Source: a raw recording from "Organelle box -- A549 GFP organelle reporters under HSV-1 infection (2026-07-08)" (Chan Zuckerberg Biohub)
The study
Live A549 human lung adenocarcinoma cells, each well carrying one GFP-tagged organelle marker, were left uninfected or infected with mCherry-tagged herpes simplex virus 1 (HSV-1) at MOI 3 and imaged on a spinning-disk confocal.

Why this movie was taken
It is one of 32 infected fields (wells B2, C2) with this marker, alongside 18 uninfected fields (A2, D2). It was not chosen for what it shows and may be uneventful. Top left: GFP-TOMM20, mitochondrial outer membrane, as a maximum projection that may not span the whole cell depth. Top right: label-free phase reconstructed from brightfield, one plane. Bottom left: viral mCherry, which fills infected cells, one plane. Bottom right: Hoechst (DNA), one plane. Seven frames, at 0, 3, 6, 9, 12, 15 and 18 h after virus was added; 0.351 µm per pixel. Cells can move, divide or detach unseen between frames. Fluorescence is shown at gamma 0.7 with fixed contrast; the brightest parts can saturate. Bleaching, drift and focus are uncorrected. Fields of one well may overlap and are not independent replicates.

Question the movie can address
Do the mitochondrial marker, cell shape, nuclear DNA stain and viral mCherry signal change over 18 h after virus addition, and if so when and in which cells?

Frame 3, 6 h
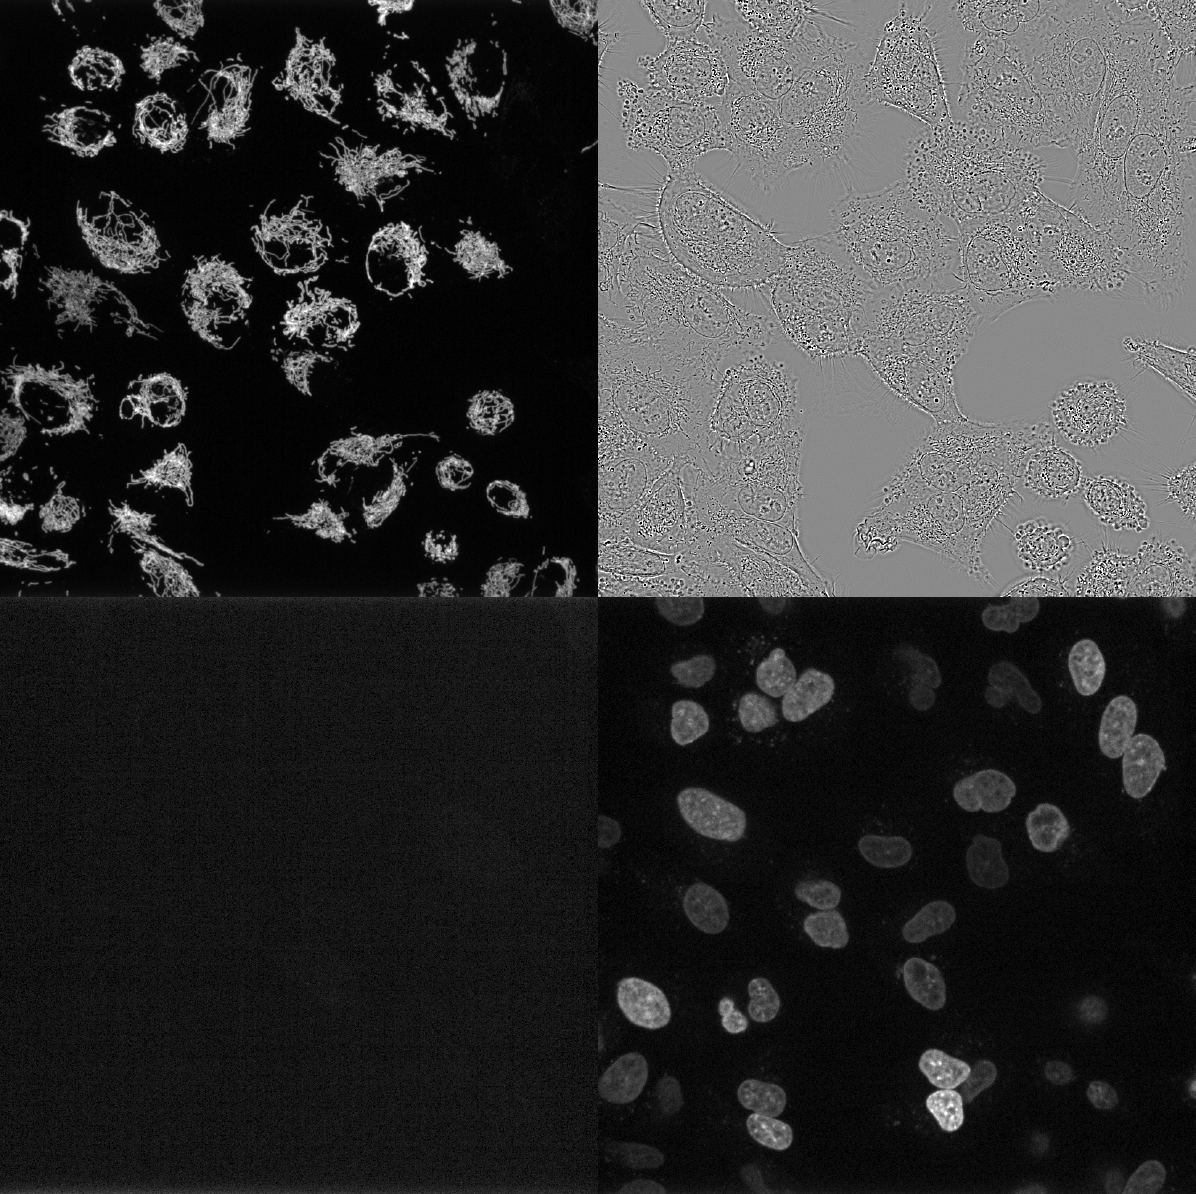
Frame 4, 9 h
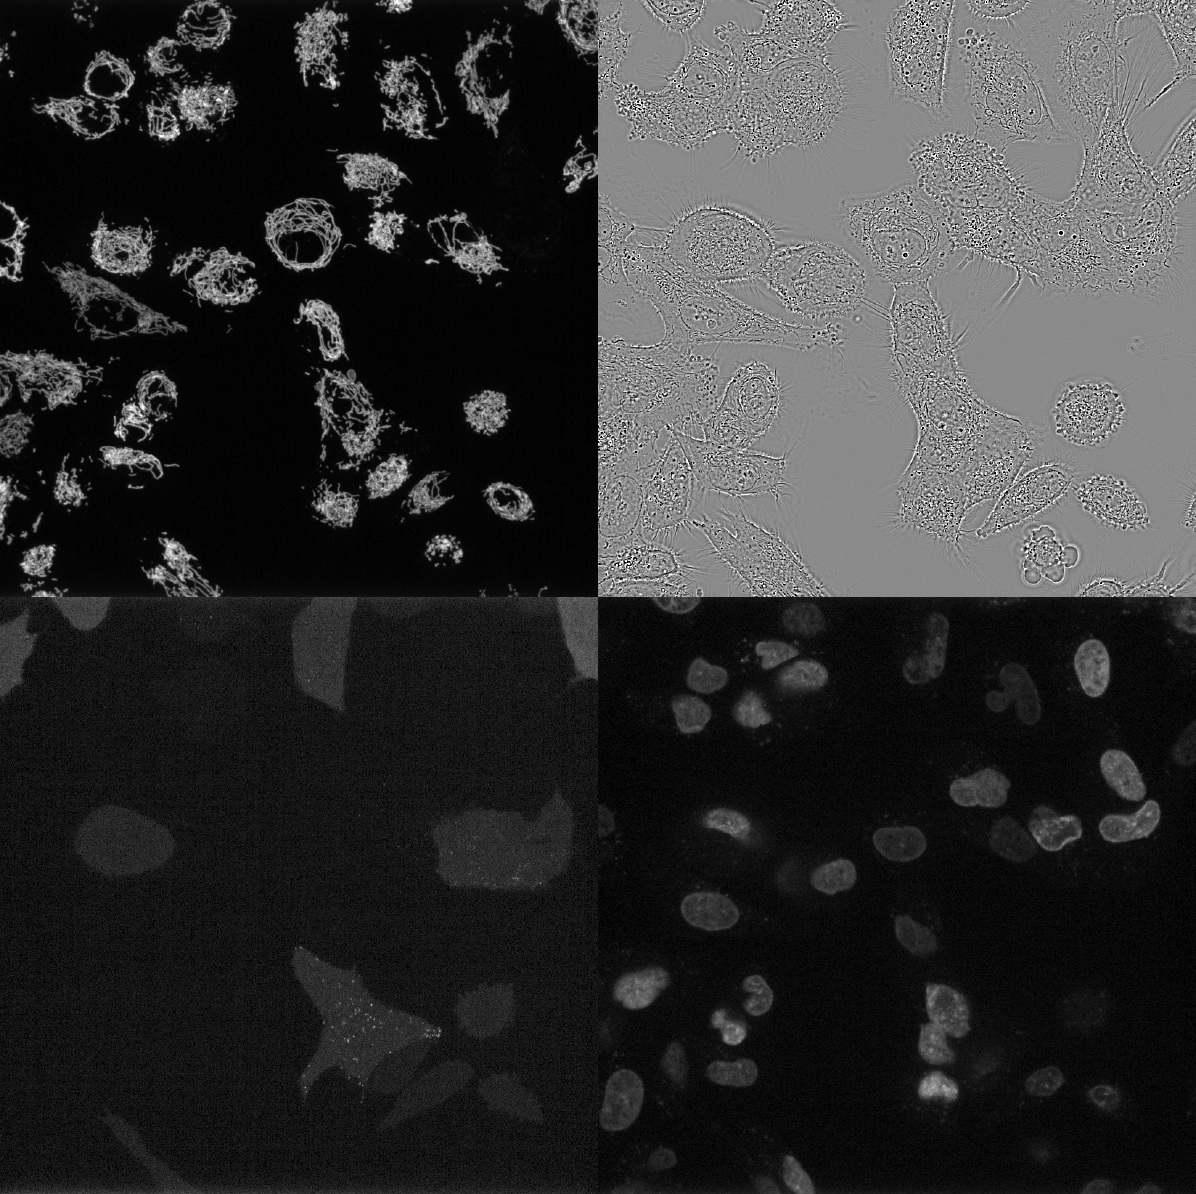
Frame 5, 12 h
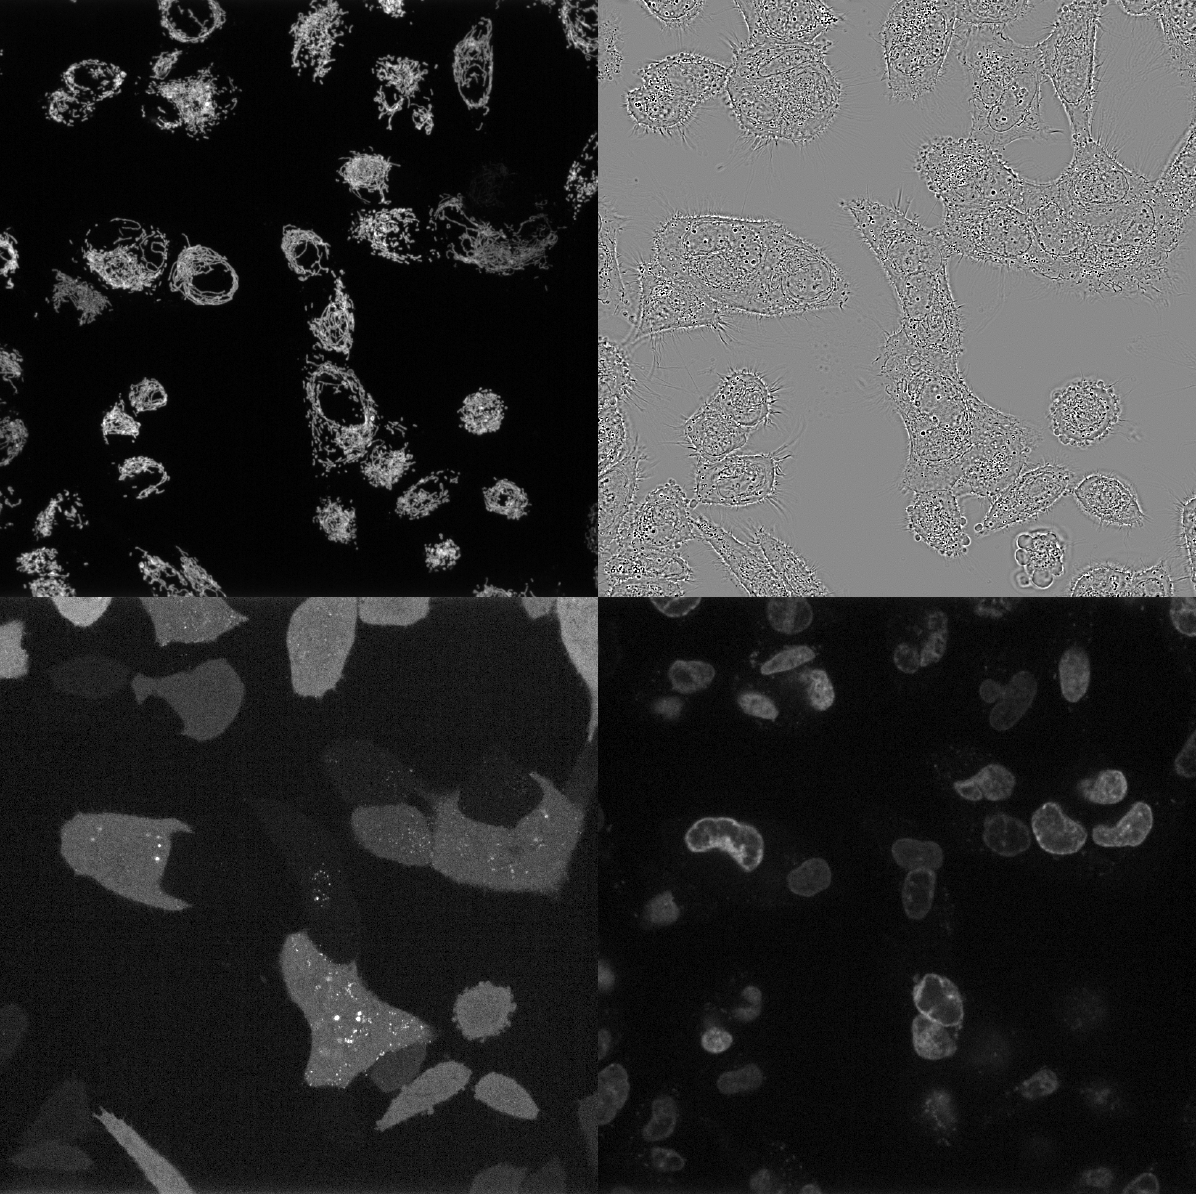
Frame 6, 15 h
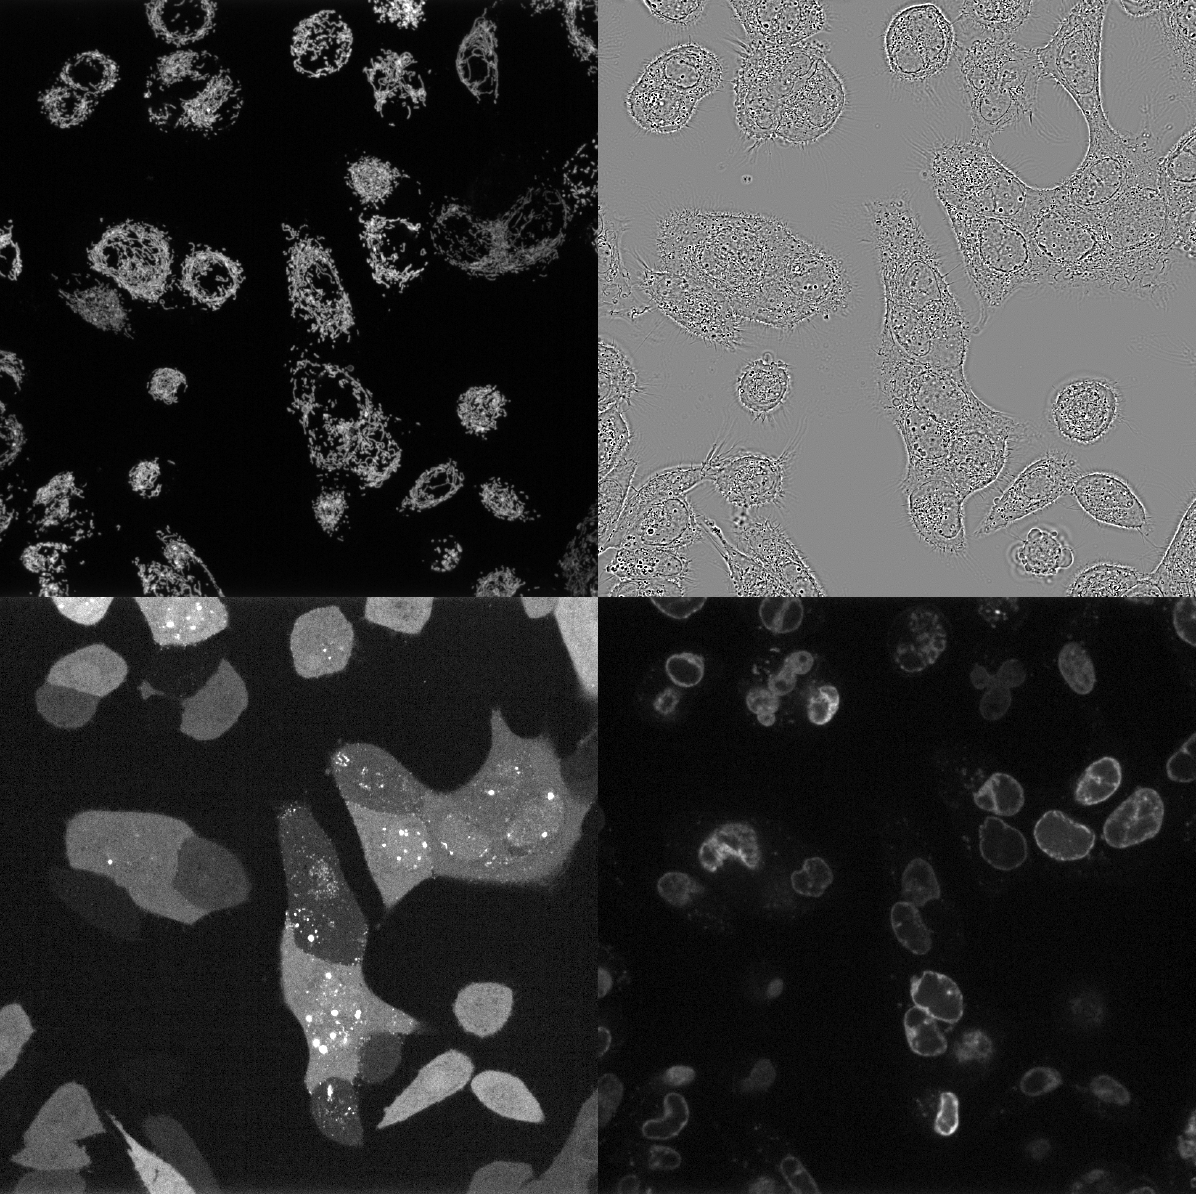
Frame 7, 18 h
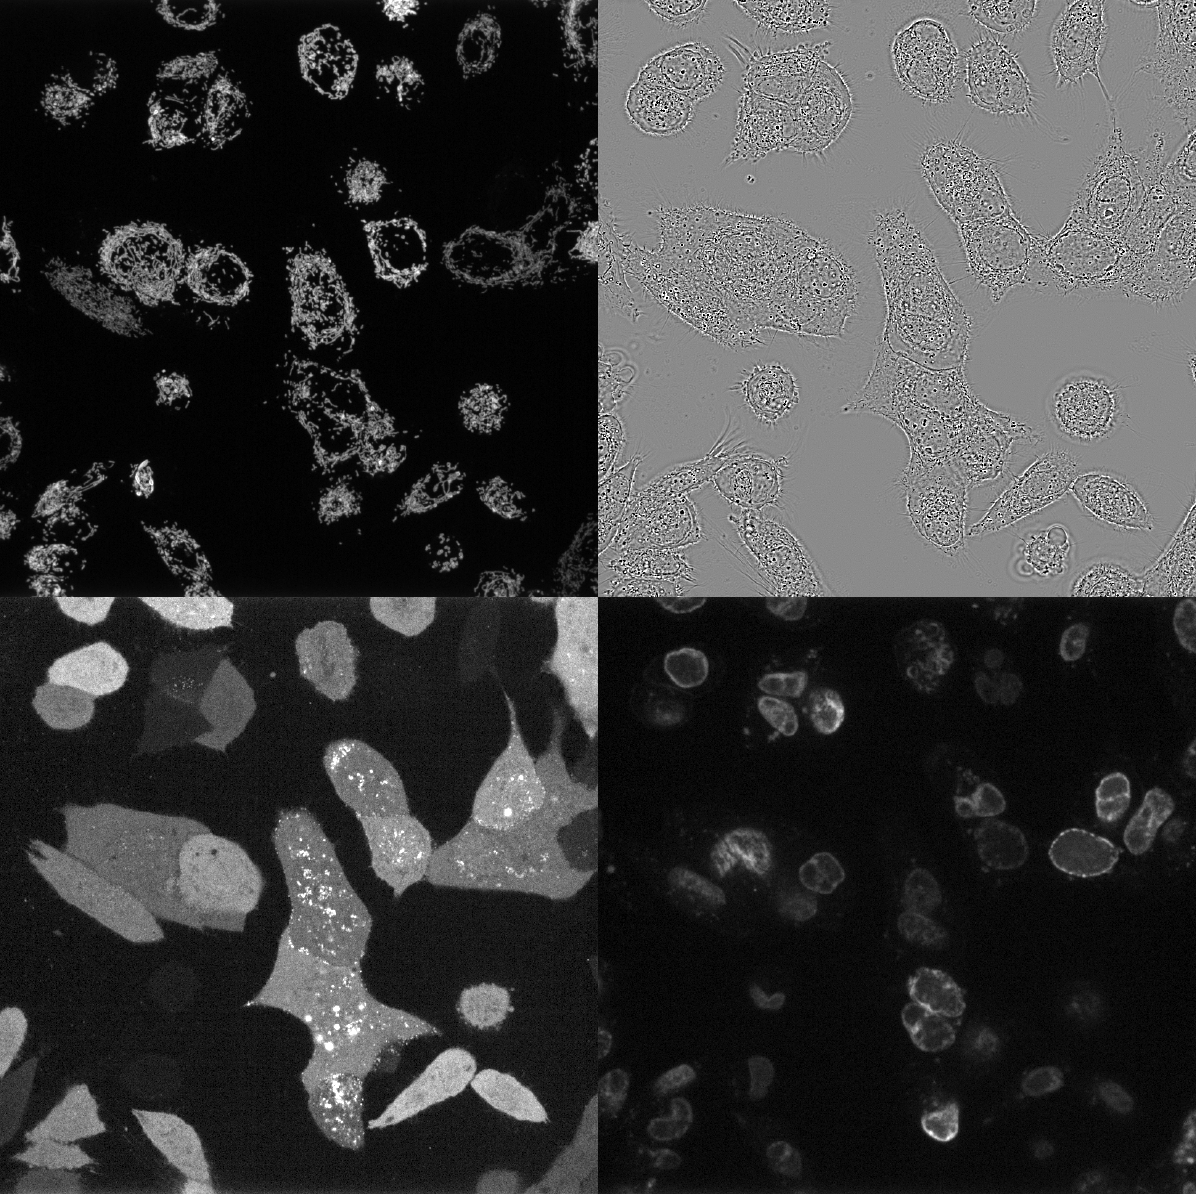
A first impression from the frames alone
Probable cell fusion in which soluble viral mCherry equalises before mitochondria mix. Seen: by 9 h mCherry is even across the pair while labelled mitochondria stay on the donor side. By 12 h labelled mitochondria surround both nuclei and the donor side dims, and by 15 h both sides look similar. Inference: the two cells fused, and the order gives a natural heterokaryon assay in which cytosol mixes first and mitochondria follow over hours by transport, membrane fusion or both. Established: HSV-1 cell fusion is considered uncommon without syncytial mutations. The falling donor signal argues against new GFP expression in the acceptor.

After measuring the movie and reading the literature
Infected cells apparently fuse and share mitochondria
In one pair of herpes-infected cells, red viral protein was even across a cell with glowing mitochondria and an unlabelled neighbour at 9 hours while the glow still sat on one side; by 12 hours glowing mitochondria surrounded both nuclei at about half their brightness, which suggests, without a membrane marker to prove it, that the two cells had fused.

Missing tests first: no membrane marker, photobleaching, z-stack or minute-scale imaging exists here, so fusion is inferred from one pair.

In that pair, one infected lung cell begins with bright TOMM20-GFP mitochondria and its neighbour with none. Faint viral mCherry is measurable at 6 h on the labelled side only. By 9 h it fills one outline around both nuclei, 58 against 53 units, with no step between them, yet 99% of GFP is still on the donor side. By 12 h labelled mitochondria lie around both nuclei, and by 18 h the sides have matching peaks. The observation is confirmed.

From 9 to 12 h total GFP changed by 8%, labelled area nearly doubled and mean brightness halved, 289 to 144, while the rest of the field lost 4%. New expression in the acceptor predicts a rising total. Two of two other GFP-negative infected cells gained no lasting GFP. Against a strict balance, the pair's total fell 26% from 3 to 6 h and 22% from 15 to 18 h.

Fusion is the best reading, about 88%. Cytosol before mitochondria is likely, about 80%, but softer: the unlabelled third cell matched the pair's mCherry at 15 h, then stood apart at 18 h without lasting GFP. Distant infected cells match within 20% in 9-12% of pairs.

Does the dimming show mitochondrial fusion? I tested the main rival, spreading of a dense clump. Cells whose area grew 1.3-1.6 times at near-constant total dimmed to 0.83 (n=12); the one that grew further gave 0.69; the pair reached 0.45. Among 652 cell-interval matches in infected fields, none showed this drop in mean with its total kept. Spreading explains part, and only one match spread comparably, so outer-membrane exchange is only slightly favoured.

The maximum projection could hide overlap or lose signal, and could create an apparent wrap around the second nucleus; it does not readily explain dimming and convergence. Fixed contrast and saturation did not produce it.

No transfer was seen in three other infected or two uninfected movies, but only one suitable cell was found in those infected fields. Virus causation is untested.

The record has no paper. The nearest opened paper shows mitochondrial proteins mixing over hours in PEG-fused HeLa cells; alphaherpesvirus-infected cells are known to fuse and share proteins, HSV-1 fusion is called rare, and a preprint reports inhibited mitochondrial fusion. What remains is one live example in infected cells: a new case of a known kind.

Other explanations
1. Donor slid over or under the acceptor, about 6%. For: GFP is a maximum projection, so overlap is possible. Against: labelled mitochondria surround both nuclei at three time points, dim to half and converge in brightness between sides.
2. Infection switched on GFP in the acceptor, about 2%. For: viral activation of silenced transgenes is plausible (recalled, not checked); the third cell showed faint mitochondria at 12 h (95th percentile 16). Against: total GFP did not rise, the donor fell, and 2 of 2 other GFP-negative infected cells gained no lasting GFP (third cell back to 4 at 15 h; acceptor 152 and 171; B_2_9 cell 10-25 including overlap).
3. Coincident mCherry at 9 h, fusion only between 9 and 12 h, about 20%; this removes the ordering, not the fusion. For: the 15 h counterexample and chance rates. Against: donor-only signal at 6 h, then no internal step at 9 h.
4. Narrow bridge or nanotube transfer, about 4%. Against: 32% of GFP lies right of the split line at 12 h and 44% at 15 h, with even mCherry.
5. Dimming by spreading of a dense clump, with transport but no outer-membrane mixing, about 45% as the explanation of the dimming. For, newly tested: in infected-field cells whose area grew 1.3-1.6 times at near-constant total, the peak ratio was 0.83 (n=12; lowest 0.63), and the one that grew 1.6-2.2 times gave 0.69. Against: the pair reached 0.45, beyond all of these; but only 1 matched case spread as far.

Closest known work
Nearest: PMC2912852 (opened): HeLa cells fused with PEG; hybrid mitochondria by 2 h, respiratory complexes fully remixed in 10-24 h, faster homogeneous mixing cited for matrix and outer-membrane proteins. Same: tagged mitochondrial proteins mix over hours in a fused cell. Differs: chemical fusion, two colours, fixed time points, no virus. Left as new: one live example in HSV-1-infected cells, with cytosolic mCherry apparently level first.
PMC4431828 (opened): VZV-infected cells fuse with neurons and pass viral and cellular proteins; similar transfer to axons with cell-associated HSV-1. Differs: axons and neurons; no mitochondria in the passages read.
PMC5962101 (opened): says cell fusion rarely occurs in HSV-1 infection; Syn mutations or salubrinal give syncytia. Differs: fixed scoring in other cells, no organelles.
PMC13585023 (opened): HSV-1 lowers MFN2 late and cleaves OPA1, MFN1 unchanged; concludes that mitochondrial fusion is inhibited. Differs: protein levels and morphology in the passages read; no heterokaryon test seen.
PMC9262197 (opened): longer, more branched mitochondria in HSV-1 infection. Differs: morphology only.

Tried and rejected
Even mCherry as a fusion test across fields: rejected, because neighbours can match without GFP transfer (third cell at 15 h; B_2_9 pair looks similar at 18 h). Counting multinucleate outlines: not done, as multinucleate-looking cells exist from the start and in controls. Bleaching: rejected, the rest of the field lost about 4% from 9 to 12 h. A phase boundary: no clear line seen, but the texture is too noisy to count. Third cell as a later fusion partner: not supported, no lasting GFP gain and distinct mCherry at 18 h; a brief faint GFP signal at 12 h is unexplained. Declumping as the sole cause of dimming: tested in a check, explains part, not excluded. The automatic negative-cell search loses cells when neighbours overlap them.

